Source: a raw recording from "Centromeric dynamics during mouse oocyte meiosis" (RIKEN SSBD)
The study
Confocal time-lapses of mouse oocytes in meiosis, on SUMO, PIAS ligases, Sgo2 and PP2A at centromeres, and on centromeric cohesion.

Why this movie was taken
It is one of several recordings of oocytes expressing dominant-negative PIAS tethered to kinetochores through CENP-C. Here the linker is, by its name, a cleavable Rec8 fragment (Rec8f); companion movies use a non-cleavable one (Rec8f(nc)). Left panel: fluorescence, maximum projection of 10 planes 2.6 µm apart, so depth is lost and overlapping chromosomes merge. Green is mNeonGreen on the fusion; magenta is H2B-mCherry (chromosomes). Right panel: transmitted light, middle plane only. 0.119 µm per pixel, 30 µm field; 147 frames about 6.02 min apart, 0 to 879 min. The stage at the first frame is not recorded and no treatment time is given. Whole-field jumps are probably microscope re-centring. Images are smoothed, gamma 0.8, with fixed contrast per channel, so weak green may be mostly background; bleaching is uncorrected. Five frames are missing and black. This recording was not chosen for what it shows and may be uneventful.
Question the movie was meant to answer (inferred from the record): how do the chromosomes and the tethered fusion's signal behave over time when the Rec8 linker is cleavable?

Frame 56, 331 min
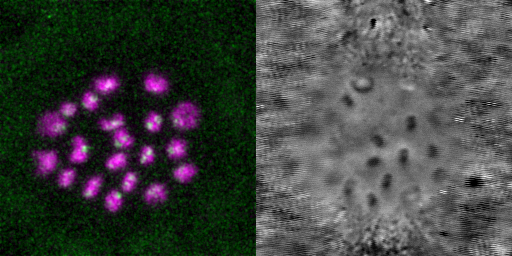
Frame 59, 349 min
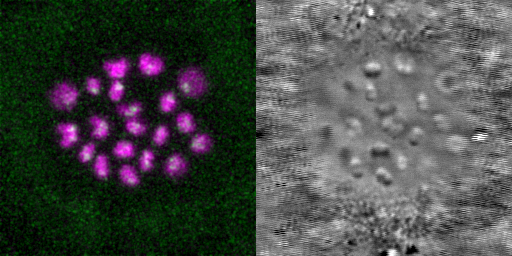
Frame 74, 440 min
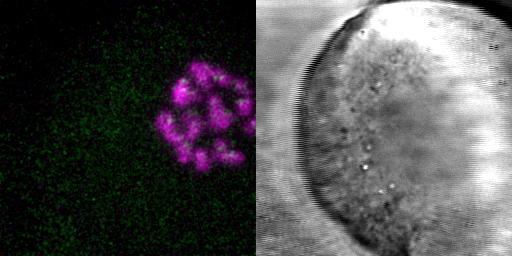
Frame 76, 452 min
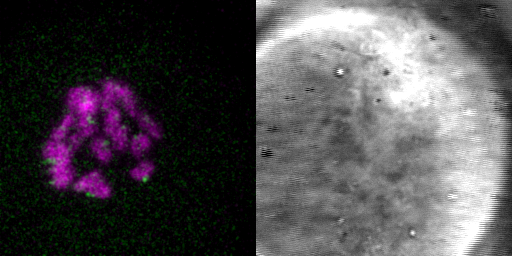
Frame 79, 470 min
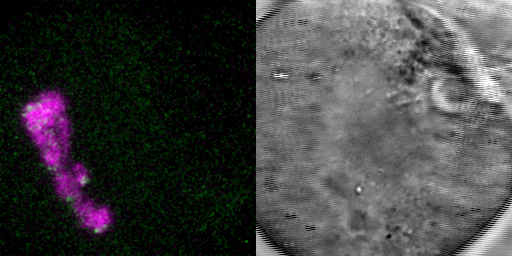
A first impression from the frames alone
Centromeric fusion drops by about half across anaphase I but does not vanish. This is the step at which separase should cut the Rec8 linker and release mNeonGreen-PIAS(dn). By the notes' measurements, mNeonGreen focus contrast falls to about half between late metaphase and 440 min, more than H2B-mCherry dims. Distinct foci remain at chromosome tips at 452 min. A partial loss would fit a linker that is mostly protected near Sgo2-PP2A, cleavage of only some molecules, or cleavage followed by reloading. The chromosomes change depth and compartment at the same moment, and non-cleavable companions also dip, so cleavage is not shown.

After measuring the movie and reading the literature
Halved kinetochore signal at anaphase is mostly artefact
When this mouse egg divides, a green kinetochore tag seems to halve, but part of that comes from comparing two chromosome sets with one, the DNA label dims about as much, and eggs with an uncuttable linker dip equally (3 of 3), so the drop does not show that the tag was cut.

The test that would show cleavage, a reference tag on the CENP-C side in raw z-stacks, cannot be run here, and the control that can be run came out against the claim: the non-cleavable fusion dips at anaphase too, in 3 of 3 oocytes.

Separase cuts Rec8 at anaphase I, so a fluorophore held at the kinetochore through a cleavable Rec8 piece should leave as homologs part. The first reader saw the foci halve and persist. The twenty brightest do fall to 0.51. But those twenty come from about forty kinetochore pairs before, and from the twenty of one set after. Matched, peak contrast falls to 0.67 and aperture intensity to 0.57, while H2B-mCherry falls to 0.70. Both sets dip in the first separated frame. Foci were already fading 1.3% per frame. An injected halving reads 0.48-0.52 in 6 of 6 movies, so the method can see one. Across movies the dip averages 0.56 in 3 cleavable and 0.59 in 3 non-cleavable oocytes.

One difference remains. At 3-5 frames after anaphase, doubled summed green per set is 0.82 and 0.96 in 2 of 2 measurable cleavable oocytes and 1.69, 1.95, 1.74 in 3 of 3 non-cleavable ones, apart in 8 of 8 background and gamma choices. Yet the cleavable oocytes lose nothing against their own trend (1.05, 1.28). The groups overlap at 1-3 and 6-10 frames under some choices. Focus per H2B overlaps at 3-5 frames, foci are equal at 45-65, and green per H2B is then higher in the cleavable group. I put some cutting at about 50%; protection, partial cutting and reloading cannot be separated.

The processing could have produced much of this. A maximum projection of planes 2.6 µm apart loses foci between planes and makes sums unreliable. Smoothing, gamma and fixed contrast with clipped black distort dim frames: zero-valued background pixels rise from 5% to 41% here, and one non-cleavable value changes from 1.95 to 1.21 with background treatment. Polar-body and oocyte sets are mixed.

The nearest paper opened, PMC12017502, already uses a Rec8 separase sensor in live mouse oocytes, with a reference colour. What would be new, how far a CENP-C-anchored linker is cut, is not established. The likely source, Ding and colleagues 2018 (cited), could not be read. The claim covers six oocytes only.

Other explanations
Dip from optics or movement in both linkers: strongly supported for the dip (H2B 0.70; non-cleavable mean 0.59). About 50% that nothing else, apart from ordinary differences between oocytes, is needed.

Partial cleavage masked by new binding of the fusion at meiosis I exit: fits the dt 3-5 difference in 2 vs 3 oocytes; not directly tested. About 20% in that full form.

Complete cleavage with no reloading: disfavoured, since foci remain 0.51-0.80 of late metaphase at dt 45-65 in 3 of 3 cleavable movies. Complete cleavage with rapid reloading is not excluded, about 10%.

Sgo2-PP2A protection of the linker: untested; no movie here perturbs or labels it.

Group differences in background, clipping, expression or which set was tracked: live. Zero-valued pixels reach 41% in main and 58% in non-cleavable L7, and L7 shrinks from 1.95 to 1.21 at dt 3-5 when no background is subtracted.

Bleaching alone: disfavoured for the step, as slopes are only 1.3-1.7% per frame.

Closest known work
Nearest: PMC12017502 (passages read). Same: live mouse oocytes, a fluorophore released from a Rec8 fragment (H2B-mScarlet-hRec8(297-506)-mNeonGreen), aligned to polar body extrusion. Different: anchored on H2B, with an anchor-side reference colour that this movie lacks. What would be left as new is only the extent of cutting of a Rec8 linker held at the kinetochore by CENP-C, which these movies do not establish.

PMC12436617 (passages read): Scc1 sensor on chromosomes in mouse oocytes; cites Ding 2018. No CENP-C tether in passages read.
PMC9656630 (passages read): review; Rec8 sensor cleavage needs Ser482, an Aurora B/C site.
PMC8629431 (passages read): argues centromere-core REC8 is cleaved by meiosis I exit while some pericentromeric REC8 is protected; endogenous REC8.
PMC4412405 (passages read): C. elegans GFP::CPAR-1 falls to 0.04 at anaphase I, the cleavage-site mutant stays at 0.85; same control logic, different protein and organism.
PMC8013787 (opened): no match for SUMO, PIAS or CENP-C.

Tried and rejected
Needed tests that cannot be run here: summing over z in raw stacks; a CENP-C-side tag as ratio reference; following both daughter sets beyond the first one or two frames. Run and failed for the claim: the non-cleavable control (dips as deeply). Run for the later difference: masks, background, gamma and pre-anaphase trend. It survives at dt 3-5 in raw ratios, but against the trend one of eight choices overlaps there (1.68 vs 1.67, median background, no gamma correction), and dt 1-3 and 6-10 fail in some choices.
A check focus counts (n=0) are invalid because the noise term was infinite; unused. Frames with a set leaving the field are unreliable; a check and 37 exclude them (a check's L32 zeros at dt 6-10 are an empty field). A check windows are not stage-matched and include edge frames. L7 shifts from polar body to oocyte set around frame 90, so its late windows mix sets. mCherry bleed-through is unlikely as green per H2B varies up to 2.7-fold.
Changed since the first filing: likelihood of some cutting lowered from 60% to 50%, novel case from 0.3 to 0.2, and measurements overlapping or reversing between groups added.

